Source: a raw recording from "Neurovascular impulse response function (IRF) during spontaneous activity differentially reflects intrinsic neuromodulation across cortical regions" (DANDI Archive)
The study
The authors use widefield imaging of dorsal cortex in awake, head-fixed mice to ask whether the coupling between spontaneous neuronal activity and haemodynamics depends on neuromodulation. Single cells are not resolved.

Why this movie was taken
It is one of many resting-state recordings, collected alongside mutant-sensor controls and noradrenergic-blockade sessions; nobody chose it for what it shows. Female Thy1-jRGECO1a mouse with an implanted cannula, window over one hemisphere, anterior up; no stimulus, and no drug is mentioned. Left: population neuronal calcium (jRGECO1a). Middle: norepinephrine (GRAB-NE). Right: total haemoglobin from reflectance (blood volume; dilating vessels brighten). All show the same field, brighter being more, as change from each pixel's clip median, so steady levels are invisible. Ranges: calcium -5.1 to +7.6% dF/F, GRAB -3.0 to +3.0% dF/F, haemoglobin -2.1 to +2.2 uM. The clip is 54 s (181 frames, about 0.3 s apart) of a longer 10 Hz recording; in the middle and right panels alternate frames are interpolated. Fluorescence was corrected for haemoglobin absorption, but vessel artefacts can remain; motion and bleaching were not corrected by the clip makers. Images are smoothed and masked. Pupil, whisking and body movement were logged. Spatial scale is not recorded; the picture may be rotated or mirrored.

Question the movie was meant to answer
How do spontaneous calcium, norepinephrine and blood volume vary over time and across the cortex, and how are they related?

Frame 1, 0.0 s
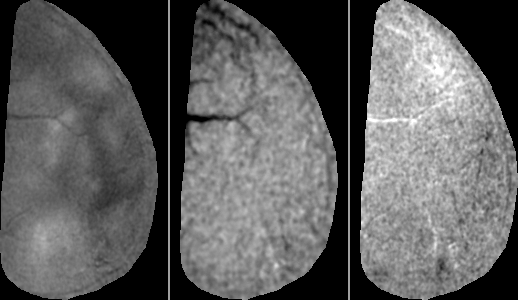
The dorsal cortex of an awake mouse is idling without a stimulus, yet its areas are unequally active. Thy1-driven jRGECO1a reports summed calcium in excitatory neurons, mostly pyramidal cells and their superficial dendrites and axons. GRAB-NE reports extracellular norepinephrine, released by widely branching locus coeruleus axons as arousal changes. Haemoglobin reports blood volume, set largely by arterioles. In other work, local activity dilates arterioles within about a second or two, while norepinephrine can constrict them and also alter neuronal firing. Following all three signals can show whether blood volume follows local calcium, norepinephrine or both.

At this moment calcium is above its clip median in a broad posteromedial patch, probably including visual cortex, and below it in a posterolateral zone, possibly somatosensory cortex. Norepinephrine is near its median, slightly lower toward the front, giving no sign of a strong release event. Blood volume is about 1 uM above its median in anterior and medial cortex but only 0.2–0.3 uM above it posteriorly and laterally, so it does not match the current calcium map; it may reflect earlier activity. A branching vessel running from the probable midline is sharply dark in GRAB-NE, which more probably reflects residual haemoglobin absorption or slight tissue displacement than local norepinephrine loss.

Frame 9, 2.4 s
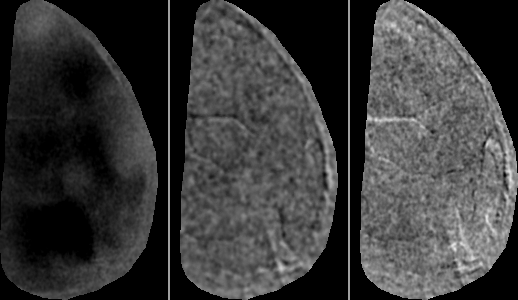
Cortical areas take turns being active over these 2.4 s, interrupted twice when nearly the whole hemisphere falls quiet together. Calcium rises in a lateral patch, probably somatosensory, at 0.3 s, drops almost everywhere at 0.6 s, and is centred anterolaterally at 0.9 s. That territory then falls below its median while medial and posterior areas rise, and at 2.1 s two separate patches are active. By 2.4 s calcium is low almost everywhere, by about 3.5% on average, lowest in medial, central and posteromedial cortex. Such synchrony suggests withdrawal of shared corticocortical or thalamic drive, perhaps a brief low-activity state of quiet wakefulness.

GRAB-NE drops across the hemisphere at exactly those two moments, by 1.4% at 0.6 s and 1.0% at 2.4 s, recovering to its median in between. Norepinephrine clearance and sensor unbinding are unlikely to run down and back within 0.6 s, and the match with calcium means that an optical change shared by both fluorescent signals could exaggerate both dips. No release surge accompanies these shifts. Blood volume loses its anterior and medial excess by 1.2 s without tracking the calcium patches, as expected of slower vessels.

The midline vessel's GRAB-NE signal briefly reverses while its haemoglobin signal stays high, so residual absorption alone does not explain it; tissue movement probably contributes.

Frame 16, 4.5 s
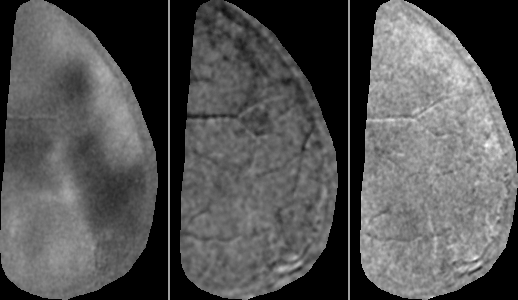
The cortex rebounds from the quiet moment regionally. By 2.7 s calcium surges in a band from the probable midline to lateral cortex, while posteromedial, probably visual, cortex stays deeply quiet. That area's silence spans two frames, making a single-frame artefact less likely there. Activity is concentrated in a lateral patch at 3.0 s, which is suppressed by 3.6 s; a central patch peaks at 3.9 s, and posteromedial and anterolateral areas are raised at 4.5 s. Corticocortical and thalamic loops probably recruit these areas in turn.

Blood volume is slightly below its median until 3.0 s, then rises from anterolateral cortex to nearly the whole hemisphere. Posteromedial tissue lags, still low at 3.6 s, about a second after its calcium trough. This fits arterioles following local activity with a delay, though one episode cannot prove it.

GRAB-NE shows no surge. It falls across the whole hemisphere at 4.2 s, to 1.2% below its median and most in anterolateral cortex, then regains three quarters of that loss by 4.8 s. Less norepinephrine could relax arterioles, but so brief a dip is hard to reconcile with transmitter clearance and renewed release. Residual haemoglobin absorption or movement is at least as likely, as the oppositely changing vessels warn.

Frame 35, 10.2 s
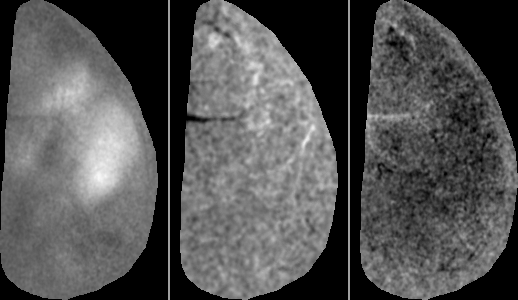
The cortex first keeps blood in its active lateral territory, then fills and drains across the whole hemisphere faster than local activity readily explains. Calcium surges in anterolateral and lateral cortex at 5.4–5.7 s while posteromedial cortex falls quiet again, and blood volume stays raised in that lateral territory at 6.0–6.6 s, consistent with delayed arteriolar dilation.

The strongest neuronal event is a burst over posterior, probably visual, and medial cortex at 7.5 s. Blood volume leaps at almost the same time, from 0.4 to 1.3 uM above its median between 7.2 and 7.8 s, and does so laterally too, where calcium is not raised. Arterioles responding to that burst alone should be slower and more local, so a systemic rise, earlier activity or movement probably contributes; paired edges along pial vessels from 7.2 to 9.0 s show that the brain is displaced.

Blood then drains, first laterally, where calcium had been low, while posterior and medial tissue holds it longest, as delayed local dilation predicts. By 10.2 s it is low everywhere, beneath a new lateral calcium surge probably too recent to have dilated its arterioles.

GRAB-NE is 1.2% low at 7.2 s and back at its median by 9.0 s, as blood falls. Imperfect haemoglobin correction could mimic this opposition. The midline vessel brightens in both signals at 8.4 s, then diverges, so its GRAB-NE signal remains unreliable.

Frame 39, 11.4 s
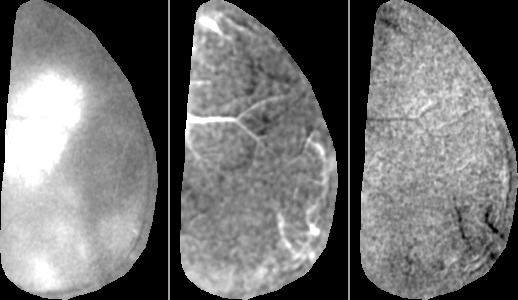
The cortex abruptly enters a much stronger active state as the mouse moves: body movement and whisking from 10 to 12 s reach their highest values so far, with body movement averaging 3.1 mV against a recording median of 1.3. The lateral calcium surge collapses by 10.5 s, leaving weak posterior activity. At 11.1 s medial cortex ignites just behind the midline vessel, and by 11.4 s activity extends across that vessel and along medial cortex, with posterior areas also raised and the hemisphere averaging 4% above its median. This territory probably includes limb and trunk sensorimotor cortex, where motor commands and sensory feedback would drive pyramidal cells together.

Paired light and dark edges along vessels and the posterolateral rim show the brain displaced at 10.8 s, opposite in direction to its earlier shift at 7.8–8.4 s. Displacement alone would not readily produce such a broad calcium surge.

Blood volume is already recovering anteriorly at 10.8 s, before the medial surge, so that surge cannot have started it; earlier activity, movement-related pressure or displacement could contribute. GRAB-NE is only slightly raised in the parenchyma, by about 0.3%. Its brightest signal lies along vessels, where the midline vessel flips sign again, so it is not evidence of release.

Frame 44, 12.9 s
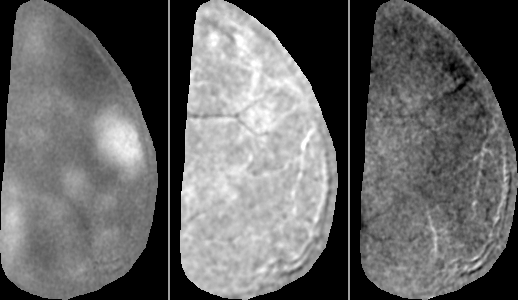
The medial activation peaks briefly but leaves the whole cortex raised, with a local vascular echo followed by a GRAB-NE rise and blood loss. Medial calcium loses a third of its excess by 11.7 s, holds through 12.0 s as activity spreads laterally and posteriorly, then fades by 12.6 s. Motor and sensory drive therefore probably outlasts the initial burst, while the mouse is still moving. Posteromedial cortex dips at 12.3 s, and a lateral, probably somatosensory, patch grows strong by 12.9 s.

Blood volume peaks at 12.0 s in medial cortex and its vessel, at 1.6 uM, about 0.6–0.9 s after the burst began, fitting rapid arteriolar dilation, possibly with movement effects. It is then lost, first and most deeply anterolaterally.

Between 12.0 and 12.6 s GRAB-NE rises about 0.9% throughout the parenchyma, after strong movement, as arousal-driven locus coeruleus release would predict. It is not proof of release: a mutant sensor unable to respond to norepinephrine, imaged in another mouse, shows hemisphere-wide swings as large and as fast. Constriction by norepinephrine could explain the blood loss, but both changes fall in the same 0.6 s step, so their order is unresolved. Blood loss is deepest anterolaterally while GRAB-NE rises more evenly, so haemoglobin absorption alone fits less well.

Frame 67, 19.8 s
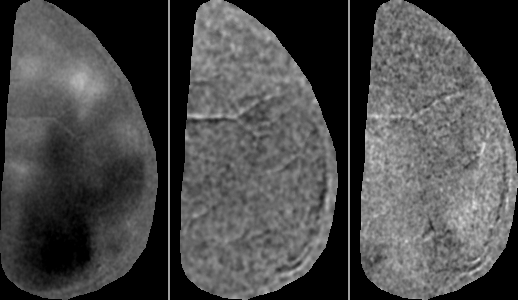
The cortex stays active for another second, quiets, then fires a second widespread burst with a fast blood response. The 12.9 s lateral activity gives way to central, posterolateral and medial activity, with calcium about 3% above its median across the hemisphere at 13.2 and 13.8 s. Blood is deeply low at 13.2 s, then rises centrally and laterally by 14.4 s as a branching lateral vessel, probably arterial, stands out. Calcium then falls, and blood drains nearly everywhere except that vessel by 16.2 s.

Posteromedial, probably visual, and medial cortex reactivate at 17.4 s. At 18.6 s strong medial and lateral foci, probably limb and whisker or face areas, are active together over a hemisphere-wide rise, comparable overall to the 11.4 s burst but stronger laterally. Body movement is above the recording median here, so movement could drive it. Blood in medial and lateral cortex climbs within 0.6 s, most strongly medially, and is mostly lost by 19.8 s, when posterior pyramidal cells are deeply quiet. Delayed local dilation fits, on its fast side.

GRAB-NE peaks at 13.2 s, almost 2% above its median, and is gone 1.2 s later as blood returns, fast for norepinephrine clearance. However, at the 16.2 s blood trough GRAB-NE is nearly back at its median after a rise at 15.6 s, so simple absorption does not explain everything; delayed constriction remains possible.

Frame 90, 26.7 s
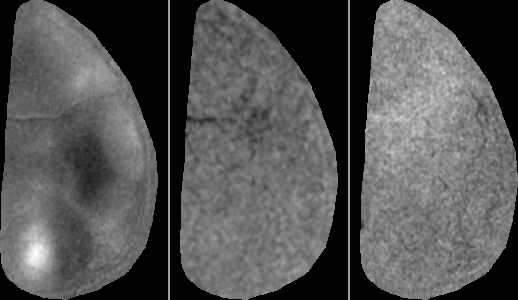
Lateral, probably somatosensory, neurons fire three separate bursts, while blood volume and norepinephrine swing without a steady relation. A large lateral patch is active at 20.1 s and deeply quiet by 20.7 s. An activity arc at 22.2 s and an anterolateral surge at 23.1 s lead to a second lateral burst at 23.4 s, over silent posteromedial cortex. The third, at 25.2 s, is the strongest and again leaves posteromedial cortex quiet. Each falls below its median within 0.3 s, too quickly for more than a brief pulse of drive, possibly from whisker input, although whisking is not unusually high. Medial and posterior cortex then fire together at 26.1 s, leaving a compact posteromedial, probably visual, focus at 26.7 s.

Blood volume rises laterally at 24.6 s, about a second after the second burst, and medially and anteriorly at 26.4 s, but these rises spread beyond the active patches, so something more global also acts.

GRAB-NE is raised at 21.0 and 23.4 s, when blood is somewhat low, and low at 24.6 s when blood returns. Yet it is near its median at the deepest blood loss, 21.6 s, and below its median when blood is low again at 25.2 s. Neither prompt constriction by norepinephrine nor residual absorption accounts for all of these swings.

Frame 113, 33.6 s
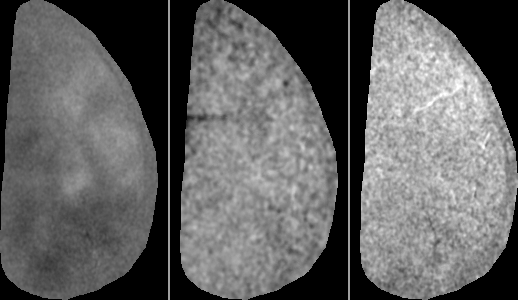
The cortex fires two widespread bursts during sustained movement, then swings through a deep loss and rapid return of blood volume. At 27.9 s pyramidal cells are active across most of the hemisphere, strongest in medial and central, probably limb and trunk, areas. By 28.8–29.1 s calcium is low almost everywhere, while anterolateral blood volume has risen, about a second after that burst. A second burst at 29.7 s is larger, strongest in medial and posterior cortex, and recurs more weakly at 30.6 s. Body movement stays well above its recording median throughout, and paired edges along vessels and the rim indicate displacement.

Lateral neurons are active from 31.2 to 31.8 s, yet blood drains anterolaterally, then across central and lateral cortex by 32.4 s. Local activity alone predicts the opposite there, so constriction or a systemic vascular change probably contributes. By 33.6 s calcium is subdued but blood volume is high nearly everywhere. An oblique anterolateral vessel stands out without the midline vessel, suggesting a dilating pial artery.

GRAB-NE is broadly raised from 30.6 to 31.8 s, including posteriorly where blood remains high, and is back near its median at the 32.4 s trough. This order weakens simple absorption and allows diffuse release followed by constriction, but movement can also disturb the signal.

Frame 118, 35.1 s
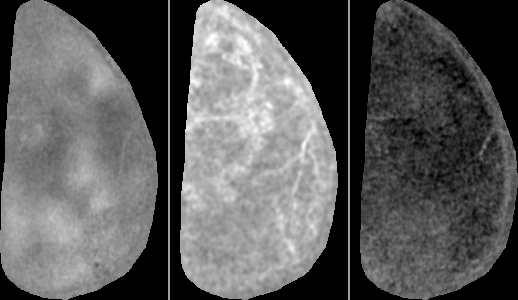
The cortex fires a brief paired burst just as blood leaves it, so local activity loses out to a hemisphere-wide vascular influence. Medial, probably limb or trunk, and posterior, probably visual, neurons surge together at 33.9–34.2 s, then fall by 34.5 s, leaving weaker patches. Blood volume drops by about 1 uM between 33.6 and 34.2 s and is deeply low by 35.1 s, even in medial cortex about a second after its burst. Posterior tissue drains least, perhaps through partial local dilation.

Parenchymal GRAB-NE stays near its median at 34.2 s, except for a modest posterior rise, and climbs strongly everywhere only by 34.8 s. This lag argues against simple absorption, but also against the visible release starting the blood loss; it may deepen it. Body movement is high until about 34 s, so a change in posture, breathing or cranial pressure could have expelled blood, though nothing here measures that. The lateral and midline vessels shine in GRAB-NE at 34.2 s without paired edges, so sideways displacement does not explain them; they still signal contamination rather than release.

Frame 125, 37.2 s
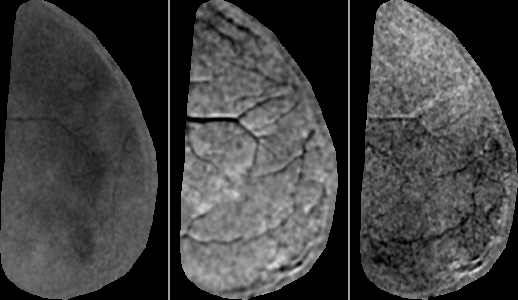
The cortex passes through a rapid relay of local activity into widespread quiet, while blood returns first to anterior cortex, not to the areas that just fired. Pyramidal cells surge in a central-lateral patch at 35.4 s, then in a compact lateral, probably whisker or face, focus at 35.7 s as posteromedial, probably visual, cortex falls silent, most deeply at 36.3 s while anterolateral neurons fire. The lateral territory drops well below its median by 36.6 s, and by 37.2 s calcium is low almost everywhere, probably as shared thalamic and corticocortical drive weakens.

Blood volume is lowest at 35.4 s, 1.4 uM below its median, and begins recovering by 36.0 s. By 37.2 s it is back near its median anteriorly but still 0.7–1.1 uM low in medial, lateral and posterior tissue, so the lateral surge brings no clear local dilation within about 1.5 s. Posterior silence may help keep blood low there.

GRAB-NE stays elevated through 36.6 s, then falls by more than 1% in 0.6 s, most clearly anteriorly. Waning norepinephrine could release anterior constriction, but residual absorption could mimic that match. Posterior GRAB-NE also falls without blood returning, which absorption explains poorly. Vessel edges at 37.2 s show renewed displacement.

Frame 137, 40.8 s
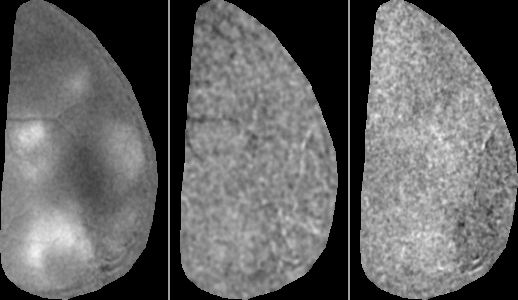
The cortex emerges from widespread quiet through a lateral and then an anterior burst, and passes activity posteriorly, while blood volume combines a global swing with local structure. Lateral, probably somatosensory, neurons fire together at 38.1 s, and anteromedial, probably motor, neurons surge at 38.4 s. Activity contracts to a central focus by 38.7–39.0 s, appears in posterior cortex by 39.6 s, and by 40.8 s occupies posteromedial (probably visual), medial and lateral patches around quiet central tissue. Corticocortical and thalamic loops probably recruit these areas in turn.

Blood refills nearly the whole hemisphere by 37.8 s, before either burst, so neither can explain it. It is already falling at 38.4 s and low by 39.0 s despite them. It returns centrally by 40.2 s, about a second after the central focus, while posterolateral tissue, quiet from 39.0 to 40.2 s, remains relatively depleted at 40.8 s. Delayed local coupling fits both.

GRAB-NE rises diffusely at 39.0 s, when blood is low, but is slightly below its median by 39.6 s. Release could contribute to constriction, yet so fast a fall again suggests contamination; persistent low blood laterally without matching GRAB-NE elevation argues against absorption alone.

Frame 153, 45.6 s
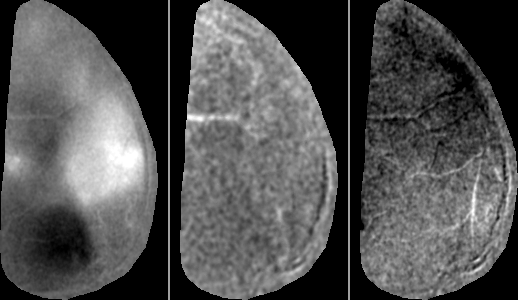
The cortex's lateral arterial tree dilates strikingly, bracketed by two lateral bursts during which posterior pyramidal cells fall silent. Anterolateral neurons surge at 41.7 s but drop below median by 42.3 s; activity reaches posteromedial and posterolateral cortex at 43.2 s. A strong medial burst at 44.4 s, with posterior activity beside it, then gives way to a large lateral, probably somatosensory, burst at 45.6 s. This repeated opposition to probable visual cortex suggests competing sensory or arousal-related drive. Body movement is high around both lateral bursts.

Blood volume falls by 42.6 s, then is 1 uM above its median across the hemisphere at 43.8 s. The lateral branches, dark at 43.2 s, become uniformly bright only at 44.4–45.0 s, which suggests arterial dilation rather than displacement. Posterior activity may contribute, but the branches also cross quiet central cortex, so upstream or systemic control is likely. Blood then drains anteriorly by 45.6 s, while lateral branches remain raised.

GRAB-NE is slightly low at 42.6–43.2 s, before refilling, and rises modestly anteriorly at 45.6 s; this fits changing constrictor tone, though contamination remains possible. During lateral filling the midline vessel is dark, as a vein might be. The oblique vessel beside it also darkens at 45.0 s, just before the anterior tissue around it drains, as an artery supplying that tissue might.

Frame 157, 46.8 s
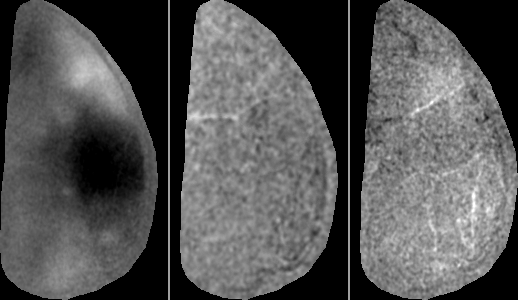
The lateral, probably somatosensory, neurons end their burst in two steps: drive stops within 0.3 s, then deep silence develops about a second later. At 45.9 s calcium there is near its median, while activity occupies an oblique medial-to-anterior band and a posterolateral patch. Suppression starts centrally at 46.5 s and fills much of the burst territory by 46.8 s, as anterolateral neurons become active. This delay suggests withdrawn thalamic or recurrent excitation, or slow inhibition, rather than only indicator decay. Posterior cortex has already left its silence by 45.9 s.

Anterior blood volume recovers from 46.2 s, before the anterolateral calcium focus, so that focus cannot have started it; the earlier burst or systemic tone could. Lateral arterial branches remain raised over silent neurons, as slow vessels would.

GRAB-NE changes little. It loses its slight anterolateral elevation as blood returns there, fitting either eased constriction or contamination, but keeps it anteromedially, where blood also returns. The oblique vessel brightens with the refilling anterolateral tissue while the midline vessel stays dark. They therefore behave as separate neighbours, the oblique one probably arterial.

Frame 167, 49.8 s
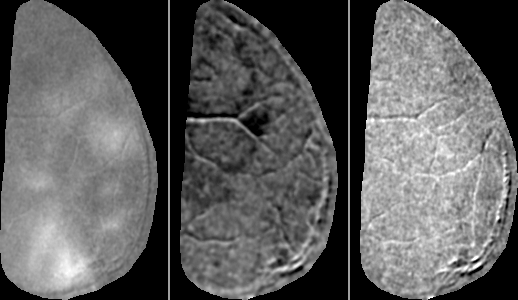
Lateral, probably somatosensory, neurons rebound from deep silence within 0.6 s, probably through renewed thalamic or recurrent excitation. Their focus appears centrally at 47.4 s and is strongest farther laterally at 47.7 s, as posteromedial, probably visual, cortex falls quiet. Medial and central patches follow at 48.3 s. Posterior and medial cortex reverse into activity at 48.9 s, and posterior activity builds through 49.8 s. The mouse is moving, with the highest body movement of the clip between 48 and 50 s, and paired vessel and rim edges show the brain displaced at 49.8 s.

Blood volume dips centrally and laterally at 47.4 s and centrally and medially at 48.0 s, about a second after the earlier silence. Delayed local coupling fits this dip. GRAB-NE shows only a small diffuse rise at 47.4 s, strongest laterally, and is below its median at 48.0 s, so it could add little. Blood then rises over most of the hemisphere by 49.2 s, beyond the lateral burst, so systemic control probably contributes. Posterolateral branches are dark then, suggesting constriction after local quiet, though displacement may contribute.

GRAB-NE falls at 49.2 s, mainly anteriorly and medially, as blood returns; waning constrictor tone and residual absorption remain inseparable, and movement distorts it by 49.8 s.

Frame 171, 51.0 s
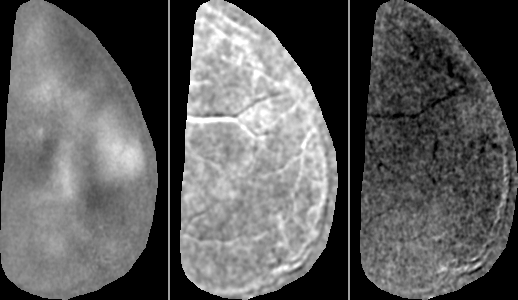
The cortex relays activity from posterior to lateral areas just after the clip's strongest movement, while blood volume swings from high to deeply low within 1.2 s. The posterior, probably visual, surge collapses by 50.1 s. Lateral, probably somatosensory, neurons fire together at 50.4 s while medial cortex is quiet; by 50.7 s a central-lateral patch of that territory is at or below its median while its anterior part stays raised. A smaller lateral focus and a central strip are active at 51.0 s, suggesting brief drive, inhibition or withdrawn excitation, then re-excitation.

Blood is already draining anterolaterally by 50.4 s, so the lateral burst is unlikely to have set the drainage off, and it has not overcome it by 51.0 s. Posterior tissue drains least, consistent with delayed dilation after its own surge. Dark anterior vessels suggest constriction or lowered filling pressure.

GRAB-NE climbs by 2.2% across the hemisphere in these 1.2 s, strongest anteriorly at 51.0 s, which fits movement-linked release and constriction. However, its lateral branches brighten as blood leaves, favouring contamination, and paired edges show that the brain is still displaced, so the light and dark lines along the midline and oblique vessels cannot be read as norepinephrine.

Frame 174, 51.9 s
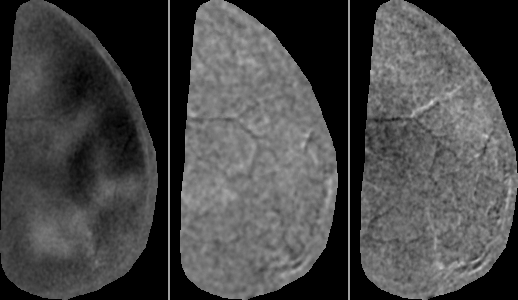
The cortex relays activity from lateral to medial-central areas and back, then falls nearly silent as blood returns. By 51.3 s medial and central neurons, probably limb and trunk areas, fire together while lateral and anterolateral neurons drop below their median and a posterior patch is quiet. Activity returns in a lateral arc at 51.6 s, probably through renewed thalamic or recurrent excitation. By 51.9 s that territory is deeply low, leaving weak posterior and lateral patches, as if excitation is withdrawn or inhibition follows.

Blood recovers in anterolateral cortex by 51.6 s, about a second after the 50.4 s lateral burst, while medial tissue that was quiet then refills last. Delayed local coupling fits this, although anterior refilling beyond the burst suggests systemic control too. The oblique vessel brightens but the midline segment stays dark, again suggesting separate vessels.

GRAB-NE falls to near its median within 0.9 s, fast for norepinephrine clearance and so suspect. Yet it also falls over still-depleted medial cortex, which simple absorption explains poorly.

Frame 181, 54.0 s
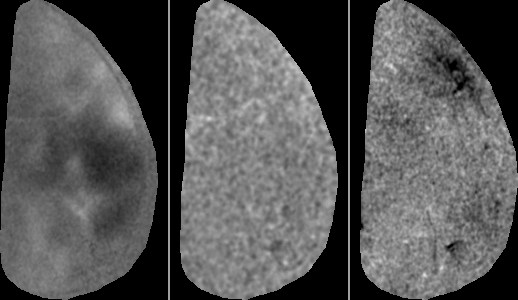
The cortex closes with a local pairing: anterolateral neurons fall quiet, then blood leaves the tissue over them. Lateral, probably somatosensory, neurons rebound by 52.2 s and fire together at 52.5–52.8 s, while anterolateral neurons stay low until 52.5 s. The lateral burst collapses well below its median by 53.1 s, briefly returns close to it, and is low again at 54.0 s as anterolateral activity returns, again suggesting withdrawn excitation or inhibition.

Blood volume reaches only slightly above its median by 52.8 s, most in anteromedial, lateral and central cortex. Anterolateral tissue then drains into a compact trough with dark vessels, clear by 53.4 s and deepest at 54.0 s, roughly 1.5–2 s after its deepest silence, while lateral blood is better preserved after its burst. Delayed local coupling fits both.

GRAB-NE stays about 0.5% low from 52.2 to 53.4 s, as the trough begins, and is near its median at 54.0 s, without a local rise over the trough. Neither local norepinephrine release nor simple absorption explains that trough well. The midline vessel is faintly bright in both signals at 53.4 s, so its GRAB-NE signal remains unreliable.

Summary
Pyramidal cells of the dorsal cortex fire in regional bursts, while arterioles set blood volume locally and across the hemisphere; locus coeruleus norepinephrine could influence both. Active patches change every fraction of a second, sometimes collapsing into near-global quiet (0.6, 2.4, 37.2, 51.9 s). The most widespread bursts came at 11.4–12.0, 18.6 and 29.7 s, with smaller ones at 7.5, 27.9 and 34.2 s; body movement was high around several of them. Lateral, probably somatosensory, neurons repeatedly fired (20.1, 25.2, 38.1, 45.6, 50.4 s). Blood volume rose locally about a second after some bursts, as in medial cortex at 12.0 s, but also swung across the whole hemisphere: high at 7.8, 12.0, 33.6 and 43.8 s, low at 10.2, 13.2, 32.4, 35.4 and 51.0 s. GRAB-NE changed diffusely, highest at 13.2, 34.8–36.6 and 51.0 s. Pupil size stayed nearly constant, so no large arousal change is evident.

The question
The movie answers partly. Calcium is fast and patchy, GRAB-NE is diffuse, and blood volume mixes both patterns. Once the hemisphere-wide average is removed, regional blood follows regional calcium by 0.6–1.2 s (mean correlation about 0.3). The hemisphere-wide swings do not: their correlation with average calcium is near zero, turning weakly negative (-0.3) 1.2–1.8 s later. A split into local, stimulus-driven and global, arousal-linked blood signals is known from mouse visual cortex [PMC4922613]. GRAB-NE opposes blood on average (correlation -0.45), as constriction through smooth-muscle alpha receptors would predict [PMC12516802], but it often moves 1% or more in 0.6 s, fast for norepinephrine. It follows whisking by about 2 s (0.75), yet a mutant sensor blind to norepinephrine, in another mouse, swings as much and follows whisking nearly as well (0.68). The mutant does not oppose blood (-0.09), so the opposition here is not obviously a general artefact. Release, residual absorption and movement cannot be separated, and whether norepinephrine changes the coupling cannot be judged from one 54 s clip.

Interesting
1. Lateral bursts are very short: calcium averages 3% above its median at the peak and is back at it 0.3 s later. Some are followed by deep silence (45.6–46.8 s), but such dips are only slightly commoner after bursts (76% within 1.5 s) than at any time (59%). Inhibition or withdrawn thalamic drive could end each burst, and 0.3 s sampling may miss the true course. Laminar recordings with interneuron silencing would test it.

2. Posteromedial, probably visual, cortex is often quiet during lateral bursts (23.4, 25.2, 45.6 s), but not always (15.0, 50.4 s). The two areas oppose each other once the shared rise and fall is removed (-0.55), although they rise together overall (0.30). Competition between sensory networks or opposite effects of whisking could explain this. I am moderately sure of the pattern, less of the areas. Mapped areas over the full recording, with whisking regressed out, would test it.

3. Blood troughs recur about every 3 s through most of the clip, faster than typical 0.1 Hz vasomotion; half of the hemisphere-wide blood variance lies at 0.2–0.45 Hz. In the same mouse under noradrenergic blockade that share is 11%, and slow swings near 0.1 Hz dominate instead. Norepinephrine could drive the fast swings, but the blocked mouse also barely moved, and body movements themselves drive spontaneous blood fluctuations in other mice [PMC8802326]. Sparse sampling could also alias breathing. The 10 Hz data, compared at matched movement and with respiration recorded, would decide.

